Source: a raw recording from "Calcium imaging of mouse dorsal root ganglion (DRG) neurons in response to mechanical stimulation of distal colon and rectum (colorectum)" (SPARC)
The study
The authors keep mouse colorectum, spinal nerves and DRGs (T12 to S1) connected ex vivo in warm Krebs solution, stimulate the colorectum mechanically and then chemically, and image whole ganglia to find which neurons respond and where they lie.

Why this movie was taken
It is one of many recordings made to survey colorectal neurons across ganglia and stimuli; it was not picked for its content and may be uneventful. It shows the T13 ganglion of a 14.8-week female (saline group). VGLUT2 sensory neurons express GCaMP6f (brighter when calcium rises); widefield. Judging by the file name, the stimulus is probably graded colorectal distension (15 to 60 mmHg); onset times are not recorded. Top: fluorescence, reduced in size. Bottom: same field, aligned, each spot's rise over baseline relative to its surroundings (black none, white 6%), lightly smoothed; whole-field changes are hidden, and movement, focus shifts or debris can also light it up. Rings or crescents there are probably dust. 175 frames, 0 to 34.8 s, one in 12 kept, so brief events can be missed. Scale not recorded; the record's pixel size and frame rate do not fit this file. Few of the ganglion's neurons serve the colon.

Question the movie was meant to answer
Do any neurons in this ganglion change their calcium signal during the recording, and if so which, when and for how long?

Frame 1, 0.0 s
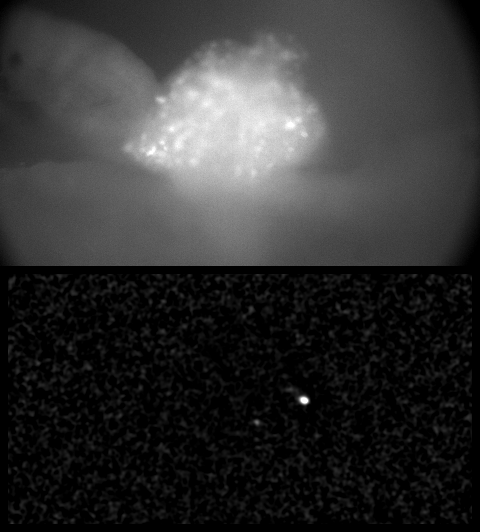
This T13 dorsal root ganglion holds the cell bodies of sensory neurons, each with one axon that splits toward peripheral tissue and the spinal cord. The few that serve the colorectum probably reach it through the splanchnic nerves. In such afferents, stretch of the gut wall depolarises the endings and spikes travel to the ganglion. When spikes invade the soma, voltage-gated calcium channels open and GCaMP6f brightens, so calcium here reports firing indirectly. The experiment probably asks which neurons follow graded distension, although the pressure onset is unknown.

The ganglion glows strongly, with many bright somata along its margins and a hazy centre where deeper cells blur together. Resting brightness reflects GCaMP expression and depth as well as calcium, so it does not identify active cells.

One neuron on the flank away from the large pale tissue, probably nerve or root, already stands well above its baseline. It coincides with a discrete soma in the fluorescence image, which favours real calcium elevation over noise. It may be firing spontaneously or still clearing calcium from earlier spikes; one frame cannot say, nor link it to the colon. A second, much weaker spot nearer the ganglion's lower edge is only a candidate. The other neurons show no clear rise.

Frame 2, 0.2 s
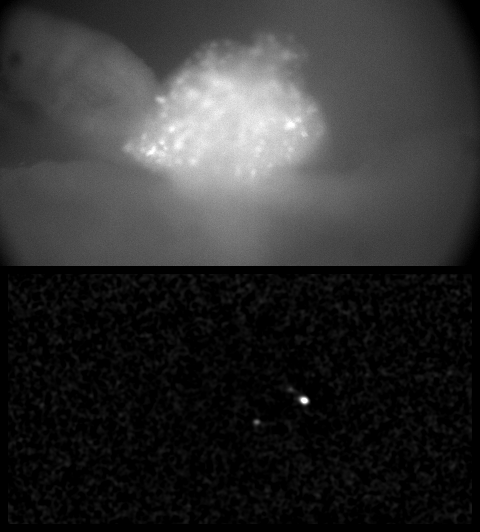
The flank neuron's calcium stays high, with no visible decline over 0.2 s. Its signal is at the top of the display range, so a modest fall or rise would be hidden. GCaMP6f and somatic calcium clearance typically take several hundred milliseconds or longer in cell bodies, so the neuron could still be firing or just clearing calcium from spikes before the recording began.

The weaker candidate near the lower edge persists in the same place, which makes chance noise less likely and a second, mildly elevated neuron more plausible. A fainter patch beside the flank neuron, toward the ganglion's interior, also remains. It could be a neighbouring soma, but scattered light or slight tissue movement could explain it too. No other neuron clearly joins them, so nothing yet suggests a newly arriving volley from the gut.

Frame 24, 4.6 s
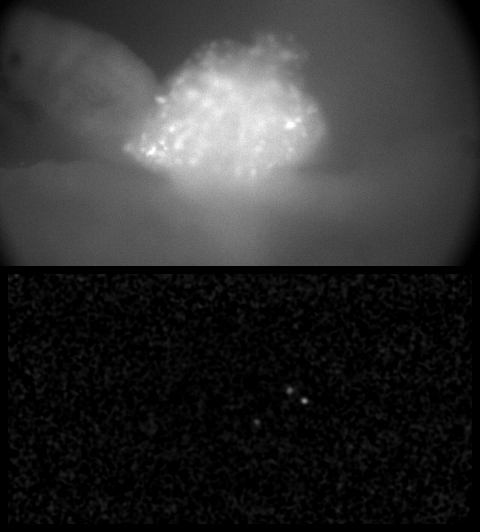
The flank neuron holds a high but uneven calcium load, then empties it in steps. Its soma wavers between about 11 and 19% above baseline until 2.8 s, highest at 1.8 s, which suggests repeated spikes topping up calcium. It falls to about 6% by 3.4 s, jumps back to 10% at 3.8 s and is near 6% again at 4.6 s. A jump within 0.2 s followed by a fall over less than a second fits a brief new burst of spikes, after which membrane pumps and mitochondria remove the calcium. The decline over these seconds is therefore not pure clearance.

The patch beside it behaves as a separate cell: it is clearest from 3.2 to 4.2 s and persists as its neighbour fades, which argues against scattered light. It overlies a very bright soma, and because that soma's centre saturates the recording, its rise of about 1% may be underestimated; slight movement of so bright a cell could also mimic one.

The candidate near the lower edge rises to about 4% near 2.8 s and falls back to about 2% by 4.6 s. That is well above the scatter, so it is probably a third active neuron. No other neuron is clearly recruited.

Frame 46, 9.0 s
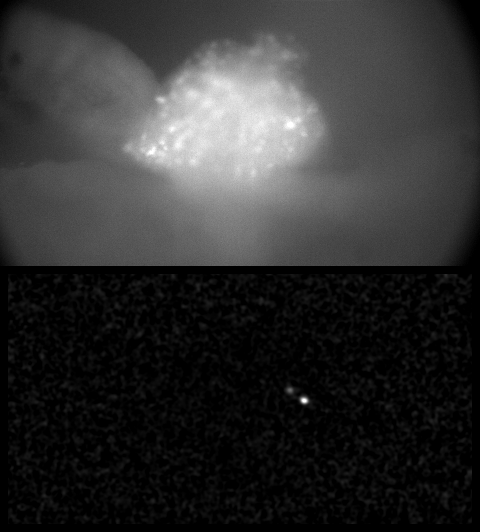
The flank neuron fires two further bursts. Its signal sinks to about 3% above baseline by 5.4 s, jumps to 8% at 5.6 s, sinks to about 2% near 7.0 s, then climbs in steps from 7.4 s to about 18% at 8.4 s. The fast rises fit calcium entry through voltage-gated channels during spikes, and the stepped climb over a second suggests a train of them. By 9.0 s the soma has already lost nearly half of that load, although the saturated display still shows it at the top. Each fall between bursts takes about a second, so spikes arriving before clearance was complete stretched the earlier decline. Repeated bursts could be spontaneous firing or a response to a fresh stretch; without pressure timing, neither is favoured.

The neighbouring cell keeps a modest signal while the flank neuron is near baseline, and weakens from 8.8 s soon after the flank neuron's peak. Holding its signal through the flank neuron's low point strengthens the case for a separate source. The lower-edge candidate sinks into background by about 6.8 s, consistent with a small calcium rise that has ended. No other neuron is clearly recruited.

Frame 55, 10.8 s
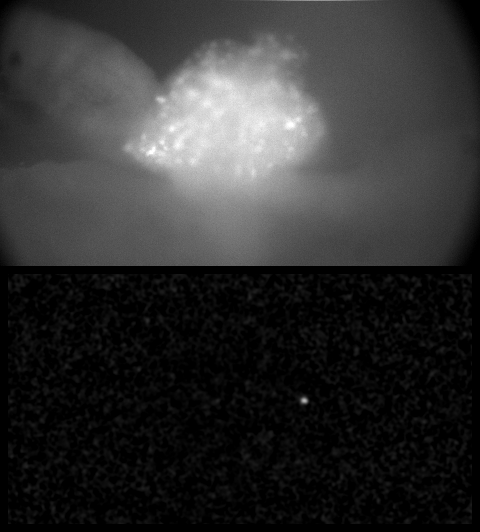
The flank neuron clears its calcium and then takes in another, smaller load. Its signal falls to about 3% above baseline by 10.2 s, jumps to about 9% at 10.4 s and is down to about 7% by 10.8 s. A fall within about a second is close to what GCaMP6f and somatic clearance usually allow, so this cell can empty fast. The smaller peak probably reflects fewer spikes, so the neuron seems to fire in repeated short bursts. Ongoing spontaneous activity or irregular firing during a held stretch would both fit.

The neighbouring cell fades steadily and is lost in background by 10.8 s. It does not follow the new rise, which further supports a separate source and argues against scattered light.

A faint patch deeper in the ganglion appears by 10.4 s and stays about 1% above baseline to 10.8 s. It is small but exceeds the scatter, so a deeper neuron, blurred by overlying tissue, may be starting to fire.

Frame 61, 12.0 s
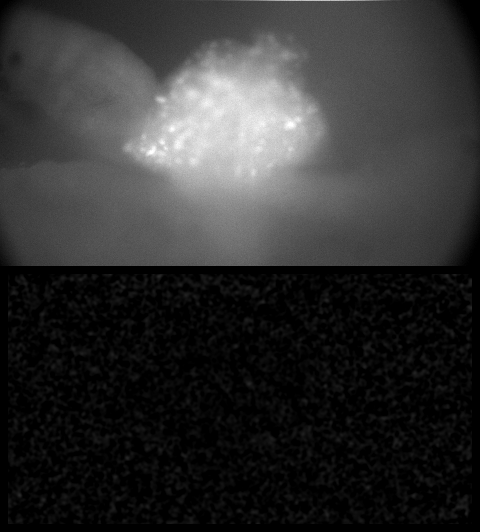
The flank neuron now clears nearly all of its calcium without taking in more. Its signal falls smoothly from 10.8 s, is down to roughly half by about 11.4 s and is within about 1% of baseline at 12.0 s. This is what clearance with few or no new spikes should look like: calcium pumps and mitochondria lower free calcium while GCaMP6f releases what it had bound. The decline takes just over a second, close to the fall after 9.0 s, which again suggests that added spikes stretched the first decline of several seconds. The neuron has therefore probably paused, although a single spike on this falling phase could be too small to see. A pause between spontaneous bursts, adaptation to a held stretch or the end of a stretch would all fit.

The neighbouring cell stays in background. The faint patch deeper in the ganglion stays raised, at about 1 to 1.5% above baseline, for this whole second. Persistence at one place makes noise unlikely, so a modestly active deeper neuron is probable.

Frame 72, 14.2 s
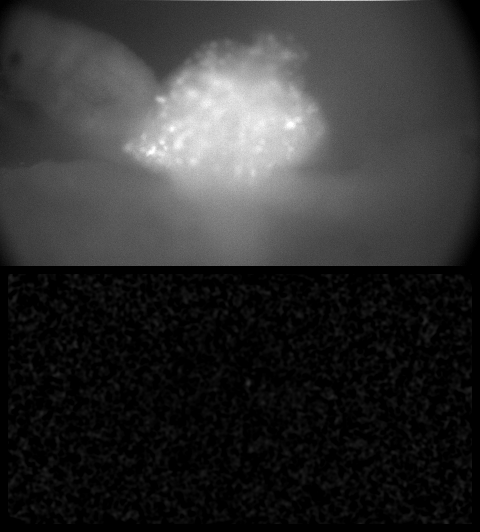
The flank neuron stays close to its resting calcium through these 2.2 s, its longest quiet stretch so far. A slight bump near 12.4 s, about 2%, could be one more spike or slow final clearance. Any sizeable burst should have stood out, so the cell has probably stopped bursting for now, although very brief events could be missed. The bursting could have been driven by a stimulus that has since ended or to which the ending adapted, or it could be spontaneous firing with irregular pauses. The neighbouring cell and the early lower-edge candidate also show no clear renewed rise.

The deeper neuron stays weakly active. Its patch remains about 1% above baseline throughout, clearest near 12.4 to 12.8 s and weaker but not lost around 13.2 s. A small, steady elevation would fit slow ongoing firing in a cell whose signal is diluted by blurred light from its neighbours. Its activity outlasts the flank neuron's bursts, so the two are not simply driven together.

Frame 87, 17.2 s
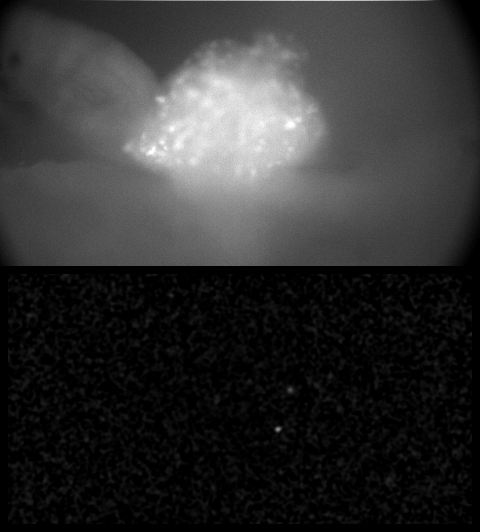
Two neurons take up calcium at different times after the quiet spell. A small soma at the lower edge, separate from the candidate seen there in the first seconds, begins to rise near 14.4 s, reaches about 2.5% above baseline around 15.2 s and is nearly back by 16.0 s. It reloads from about 16.6 s and reaches about 5% at 17.2 s. This rise, fall and larger rise fit two short bursts of spikes, so it is a convincing active neuron.

The very bright flank soma, the former neighbour of the bursting flank neuron, rises from 15.8 s, is highest near 17.0 s and has begun to dim. The different timing argues against a shared tissue shift. The flank neuron that burst earlier stays quiet.

The deeper neuron keeps its small elevation, clearest near 15.6 s. A second interior patch rises to about 1 to 1.5% around 14.8 to 15.8 s and, after a dip near 16.2 s, is weakly raised again by 17.2 s; it is probably another blurred neuron. Staggered onsets could reflect a stretch recruiting endings with different thresholds, or independent spontaneous firing.

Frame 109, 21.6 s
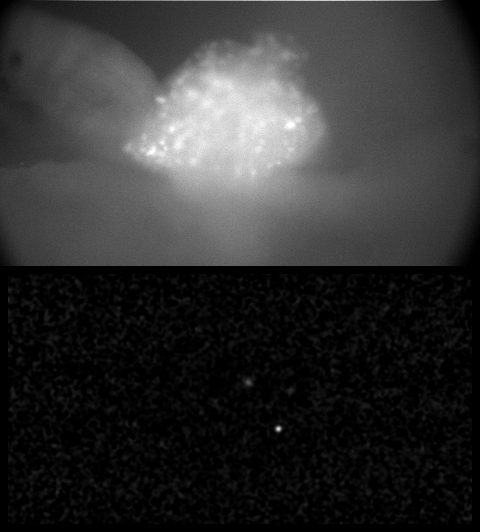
The lower-edge neuron takes in its largest calcium load so far and holds most of it. It peaks at about 6.5% above baseline near 17.6 to 18.0 s, loses half of that by 18.6 s, then climbs to about 9 to 10% from 19.4 to 21.0 s before easing to about 7% by 21.6 s; the small soma also stands out more in fluorescence. Because this same cell halved its signal within about 0.6 s, a high level lasting almost two seconds probably needs continued spiking that keeps calcium channels opening.

The very bright flank soma stays modestly raised, wavering around 18.0 s, highest near 19.6 s and almost gone by 21.6 s. The deeper neuron, weakly active until now, strengthens from about 17.6 s to about 2.7% near 20.8 s and then eases slightly. The second interior patch also remains weakly raised.

Several neurons are thus active together. That could reflect shared drive from a stretch, but their differing time courses also allow independent firing.

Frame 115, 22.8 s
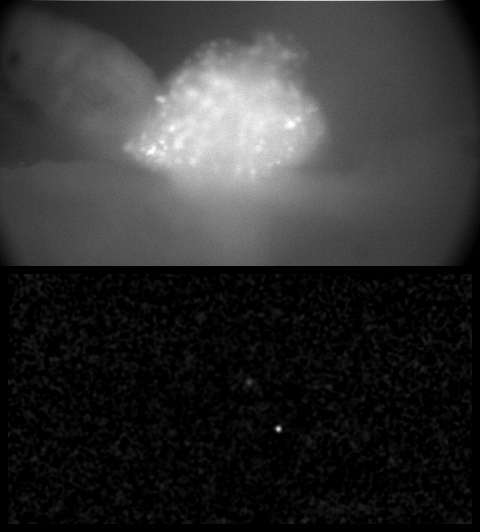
The flank neuron fires again after about ten seconds of near silence. Its signal is absent at 21.8 s, about 4% above baseline at 22.0 s and down to about 1% by 22.8 s. The rise coincides with the very soma that burst in the first twelve seconds. A jump within 0.2 s and a fall within a second fit one or a few spikes; in a similar preparation GCaMP6f follows individual spikes in DRG somata at low firing rates [PMC6513768]. The very bright soma beside it, whose own signal is fading out, shows no matching jump.

The lower-edge neuron holds a somewhat lower level, about 7 to 8%, and has now been raised for more than three seconds since its climb, which strengthens the case for sustained spiking. The deeper neuron stays modestly raised, near 2%. A held stretch could drive sustained and brief firing in different afferents, but independent activity fits equally well.

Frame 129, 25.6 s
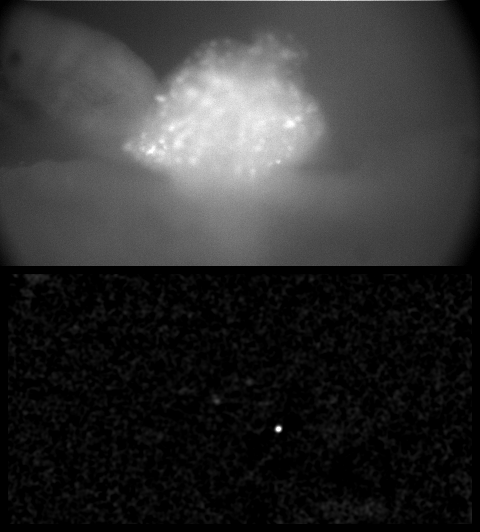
The lower-edge neuron adds calcium on top of an already long elevation. Its signal is near 7% above baseline at 23.2 s, rises from 23.6 s and reaches about 11 to 12% from 24.0 to 25.6 s, while the small soma stands out more in fluorescence. It has now been high for over six seconds. With clearance running throughout, this second climb probably needs faster spiking or another burst, rather than slow emptying of an earlier load. A stronger stretch or accelerating spontaneous firing would both fit. The tissue shifts very slightly from 23.0 s and many somata dim a little, but this cell brightens against that trend, so its rise is real.

The deeper neuron fades from about 2 to 1.3% but stays above its baseline. The second interior patch strengthens to about 2% at 25.6 s. Both changes are small enough for the shift to have contributed, so only the persistence of these two sources is secure. The flank neuron shows no new rise, and a small signal in its very bright neighbour could be masked.

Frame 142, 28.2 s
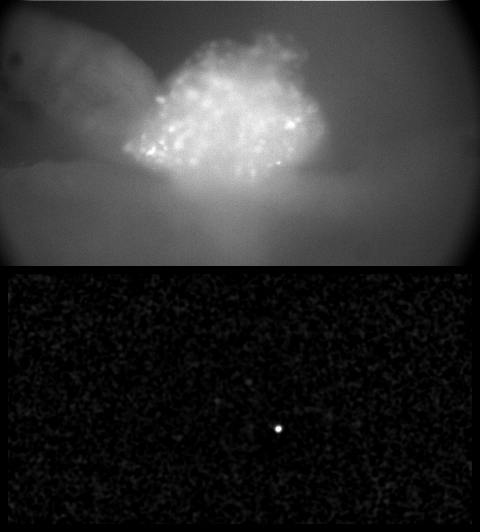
The lower-edge neuron holds its large calcium load without a fall. It stays about 11 to 12.5% above baseline, then reads 14 to 15% from 28.0 s. That last step coincides with the tissue slipping back into its earlier position, so it may be sharper focus and not extra calcium. Because this cell earlier lost half its signal in about 0.6 s, a load held for about four seconds since 24.2 s most likely needs continued spiking that keeps calcium channels open. A slowly adapting afferent under held stretch would behave this way, but so would a spontaneously firing cell. Mitochondria can absorb a large load and release it slowly, so they may help to sustain the plateau, but they need not be its main cause.

The two interior neurons stay weakly raised, at about 1%, and the second has a small upturn near 27.6 s. Neither shows a large new load, and the flank neurons remain quiet, so activity is concentrated in one cell rather than spreading through the ganglion.

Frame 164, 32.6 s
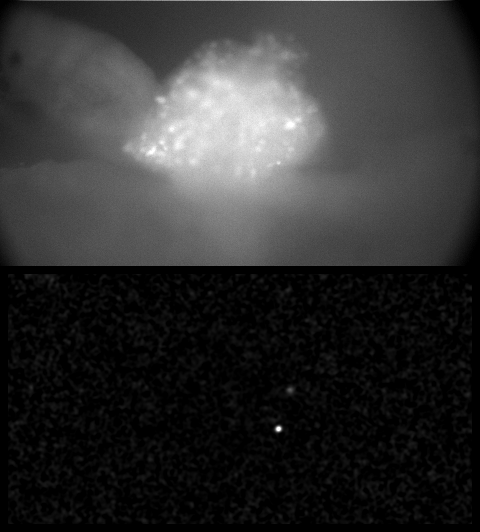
The flank neurons fire again while the lower-edge neuron begins to ease. The lower-edge signal declines from about 14% above baseline at 28.4 to 29.4 s to about 12% by 32.6 s, while most other somata stay steady, so its calcium load is probably falling slowly. A drop this gradual, in a cell that can clear within a second, suggests slowing spikes more than silence, perhaps with mitochondrial release.

The flank neuron that burst at the start jumps by about 3.5% at 31.2 s and is near baseline by 32.0 s. This repeats its event at 22.0 s in size and shape, so one or a few spikes are again likely.

The very bright soma beside it rises briefly near 30.2 s and again from 31.6 s, and is clearly raised by 32.4 to 32.6 s. A modest burst of spikes would explain this, because the tissue is still at this time; slight movement of so bright a cell is a less likely alternative. The interior neurons fade by about 30 to 31 s. These staggered events still allow either stretch recruiting endings with different thresholds or independent firing.

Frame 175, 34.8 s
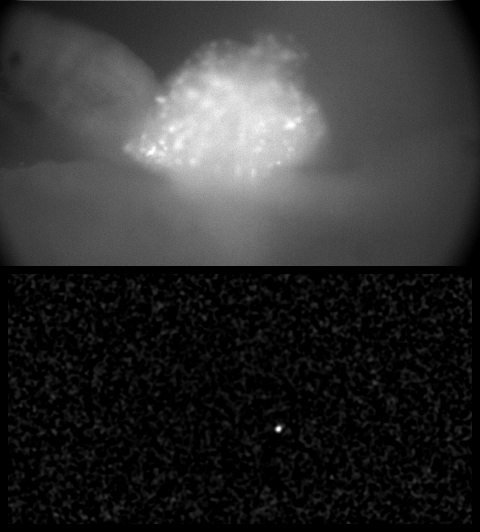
The lower-edge neuron keeps its calcium high to the end of the recording but continues to ease, from about 12 to between 10 and 12% above baseline. The saturated display hides most of this decline. Continued but slowing spiking is the likeliest support, with mitochondrial release perhaps helping. The very bright flank soma clears its latest small load: its signal weakens by 33.0 s and is lost by about 33.6 s, which fits a brief burst followed by normal clearance. The coarser flicker at 34.8 s is field-wide noise and not recruitment.

Overall, this movie shows one flank neuron bursting until about 12 s and firing briefly again at 22.0 and 31.2 s, its very bright neighbour rising modestly and intermittently, a weak neuron active in the first six or seven seconds, and the lower-edge neuron active from 14.4 s and almost continuously raised from 16.8 s. Two deeper neurons are weakly active, one from about 10 to 30 s and one mostly from 14.6 to 28.6 s. The sustained cell could be a stretch afferent, but without pressure timing spontaneous firing remains possible, and none is shown to serve the colon.

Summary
T13 sensory somata take up calcium when spikes open voltage-gated channels, and GCaMP6f brightens; pumps and mitochondria then clear it. A flank neuron was already loaded at 0.0 s (11 to 19% above baseline), fell in steps with reloads at 3.8 and 5.6 s, burst again to 18% at 8.4 s and to 9% at 10.4 s, and was near rest by 12.0 s. It fired briefly again at 22.0 and 31.2 s. Each load cleared within about a second. Its very bright neighbour rose modestly until about 10 s, from 16 to 21.5 s, and near 30.2 and 32.4 s.

A lower-edge neuron rose briefly near 15.2 s, reloaded at 16.8 s, reached 9 to 10% from 19.4 s and about 14% near 28 to 29 s, then eased to about 10 to 11% by 34.8 s. A different, weaker cell near the lower edge was raised only until about 6.5 s. Two deeper neurons were weakly active, one from about 10 to 30 s and one mostly from 14.6 to 28.6 s. Most somata showed no clear change.

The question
Yes for activity, no for its cause. Two neurons are clear: the flank neuron (active until about 12 s with gaps, then at 22.0 and 31.2 s) and the lower-edge neuron (about 18 s almost continuously, still high at the end). The early weak neuron (up to 4%) and the first deeper one (up to 2.7%) are likely. The second deeper one (about 1 to 2%) and the very bright neighbour (about 1%, with its centre saturated in the recording) are less secure, and a slight tissue shift from 23.0 to 27.8 s blurs small changes. The flank neuron's onset precedes the recording and the lower-edge neuron's end follows it. Times rest on an uncertain frame rate.

In two other distension recordings and a mucosal-flow recording of this ganglion, the same flank and lower-edge somata also rise, with no time course that repeats across the recordings. If the stimuli began at similar times, that favours ongoing firing over a fixed response to pressure. Without pressure timing, neither stretch responses nor a colonic target can be shown.

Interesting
1. The flank neuron fires in bursts while the lower-edge neuron holds a plateau, although the lower-edge cell also halved its signal in about 0.6 s near 18 s. Its plateau therefore probably needs continued spiking, perhaps helped by mitochondrial release. Splanchnic muscular afferents adapt faster to held distension than pelvic ones [PMC6288476], so a plateau of many seconds is not the expected splanchnic stretch response. The contrast is firm; the cause is uncertain. Logged pressure steps with single-fibre recording and a blocker of mitochondrial calcium release would test this.

2. The flank neuron is active in both distension and flow recordings. Afferents that respond to both stretch and mucosal stimulation are reported only in the mouse pelvic pathway, not the splanchnic one [PMC6288476], so ongoing firing, or a target outside the colon, seems likelier. Confidence is moderate. No-stimulus recordings and lidocaine on the nerve would measure spontaneous firing.

3. The lower-edge soma is inconspicuous at 0.0 s but distinct at 25.6 and 34.8 s, while most of the brightest somata stay unchanged. Low resting calcium or low GCaMP expression could explain this, and resting brightness is a poor guide to activity. I am fairly confident of the observation. Nerve stimulation plus a calcium-independent marker would separate expression from calcium, and retrograde tracing would identify colonic cells.

